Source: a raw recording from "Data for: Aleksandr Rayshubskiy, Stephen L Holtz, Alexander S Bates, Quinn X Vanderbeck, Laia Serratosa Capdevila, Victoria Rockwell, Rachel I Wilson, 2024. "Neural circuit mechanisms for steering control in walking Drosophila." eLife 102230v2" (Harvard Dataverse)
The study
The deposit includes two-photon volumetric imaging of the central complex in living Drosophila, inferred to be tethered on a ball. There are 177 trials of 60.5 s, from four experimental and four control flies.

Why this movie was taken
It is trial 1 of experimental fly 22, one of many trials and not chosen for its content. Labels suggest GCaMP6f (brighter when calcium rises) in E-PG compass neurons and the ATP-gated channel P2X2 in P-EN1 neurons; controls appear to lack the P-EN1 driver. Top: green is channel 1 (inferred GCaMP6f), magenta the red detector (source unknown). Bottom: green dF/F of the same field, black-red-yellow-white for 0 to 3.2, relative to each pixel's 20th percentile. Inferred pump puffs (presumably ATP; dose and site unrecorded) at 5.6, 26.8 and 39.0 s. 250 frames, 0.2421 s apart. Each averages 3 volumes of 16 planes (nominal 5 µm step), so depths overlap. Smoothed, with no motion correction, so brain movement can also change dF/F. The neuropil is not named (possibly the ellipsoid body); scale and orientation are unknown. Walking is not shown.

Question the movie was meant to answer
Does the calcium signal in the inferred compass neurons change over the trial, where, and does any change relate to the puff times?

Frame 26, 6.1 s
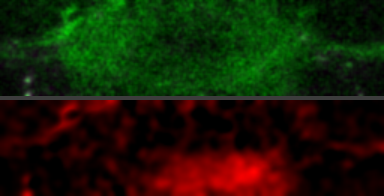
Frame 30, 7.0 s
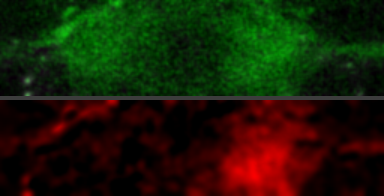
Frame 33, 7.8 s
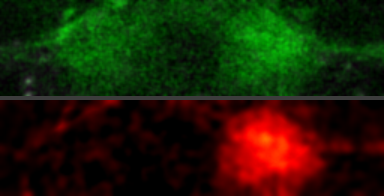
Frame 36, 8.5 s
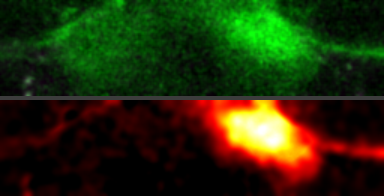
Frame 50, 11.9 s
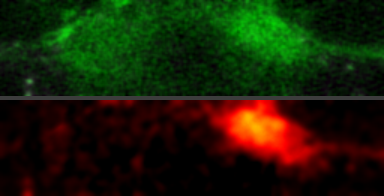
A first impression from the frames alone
Two puffs evoke the same lopsided arc, with the peak beside the usual flank and a shoulder toward the midline. Seen: the compass neurons form an arc within about half a second of puffs 1 and 3 (6.1 and 39.4 s). Both arcs peak at essentially the same spot, with a shoulder reaching across the lower middle. Spontaneous lower-middle bumps (23.6 to 26, 36.9, 54 to 56 s) mostly peak nearer the midline or the opposite flank. The peak differs about twofold (about 1, then above 2) but the site does not. Inference: a fixed pipette may depolarise the same few P2X2-bearing P-EN1 cells, whose anatomical targets set the position while circuit state or dose sets the strength. The shoulder could mark a second, less strongly driven wedge. The matched site and profile say more about ATP than activity in this region alone, because such activity also starts spontaneously.

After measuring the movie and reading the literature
Puffs send the compass bump to one place
In a fly whose turn-sensing neurons are thought to be switched on by a chemical puff, two of three puffs made compass activity appear at the same spot, which the source paper already says is the usual result; the lopsided shape is not specific to puffs.

First, what could not be tested: the other trials of this fly, a moved pipette, dose and walking are not available, so mechanism is inferred. And in this movie alone, the same-site claim over all three puffs is not significant (p=0.14-0.19).

Compass (E-PG) neurons carry one bump of activity around the ellipsoid body, and P-EN neurons push it round when the fly turns. Here P-EN1 cells are inferred to carry an ATP-gated channel, so a puff should act as a fictive turn.

After 2 of 3 puffs an arc appeared at x about 249 px within about half a second; averaged peaks were 4.5 px apart, and the second was about twice as strong. Summed over the arc these were the fastest rises. Brain movement is too small to explain them. Puff 2 instead met a bump on the other side and only a brief rise near x=172 followed.

The lopsided shape is not a signature of ATP. Spontaneous activity at 29.3 s and 43 s peaks at the same place; frame 179 matches both evoked profiles (0.93, 0.86), and puff 1's local rise is nearly equalled spontaneously (0.73 versus 0.70). With a different baseline floor the skew of puff 1 vanishes (1.60 to 0.95) and the dF/F peaks move. Averaging, cropping and normalisation can shape the skew; they cannot create the site, which is seen in unnormalised green.

The missing test was whether each puff raises activity at the site predicted from the other puffs. It does for 13 of 14 experimental puffs (4 movies) and 0 of 13 control puffs (2 movies) at the same level. Contrary results: fly 19 fails the map and clustering tests (p=0.19, 0.34), fly 17's clustering is p=0.10, fly 23's total rise is p=0.58, and one control puff falls below 5%. These are one movie per fly.

The source paper already says this: ATP was ejected in the bridge near glomerulus 4, and 'the bump tended to jump to the same location in every trial' of an experiment. Figure 4's caption covers jumps in both genotypes. No passage read describes the shoulder or the amplitude difference.

The best reading, about 88% for these movies, is that one pipette repeatedly excites much the same P-EN1 cells, placing the bump repeatably. The site is seen; the cells, the wiring rule, the cause of the strength difference and why puff 2 missed are untested. The site is known, the skew probably ordinary, and interest low.

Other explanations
1. Coincidence with spontaneous movement: about 7% for this movie's pair. For: points (a)-(d) in the observation. Against: summed-arc rises are largest after puffs 1 and 3; 13/14 experimental versus 0/13 control puffs. 
2. Brain movement from the pressure pulse: under 3%. Against: small shifts, at most 0.16 dF/F simulated, controls lack it. 
3. Puff dye in the green channel: under 2%. Alexa594 is red and ejected in the bridge; the green change fills a ring sector and its output tract. 
4. Shoulder as a second driven wedge: about 15%, open. For: two peaks at fly17 frame 43 (x 150, 244) and fly23 frames 70-71 (x about 147, 199). Against: lobes inconsistent across puffs; an old bump fading within one three-volume average looks the same; frames 178-180 show the shoulder without a puff at that moment. 
5. Shoulder as ordinary bump width on a foreshortened, cropped, unevenly bright ring: about 70%. For: depends on normalisation and occurs spontaneously.

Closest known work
Nearest, opened: PMC12279373, same preparation, states the same landing site per experiment. Left as new: only the profile shape and the twofold amplitude difference at a fixed site, neither of them shown here to be puff-specific or explained. Green et al. 2019, cited there for the method and prior bump jumps: not in the collection under the id tried, unread. Green et al. 2017: not found under the id tried, a lead from memory only. PMC5440168 (opened by keyword): stimulates P-EN while imaging E-PG in dissected brain; no landing-site test in passages seen. PMC10881397 (opened by keyword): ATP/P2X2 in the bridge but in PFL2 cells. PMC10881393 (opened by keyword): no P2X2 match. PMC5529380, PMC5306390: search results only, ring models.

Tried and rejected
Motion, duplicates, saturation: do not explain the arcs. Stereotypy over all three puffs in this movie: not significant. Puff-specific skew: rejected. Discrete second wedge: inconsistent. Control null is informative because the same leave-one-out test detects 13/14 experimental puffs. Could display processing produce it? The site, no: it is in unnormalised green. The skew and exact dF/F peak, partly: percentile baseline, floor, smoothing, three-volume and 16-plane averaging and cropping can all shape them. Not run: all trials of this fly, other control flies, moved pipette, dose, walking; data not available here. Ring geometry was set by eye in the angular plots only.

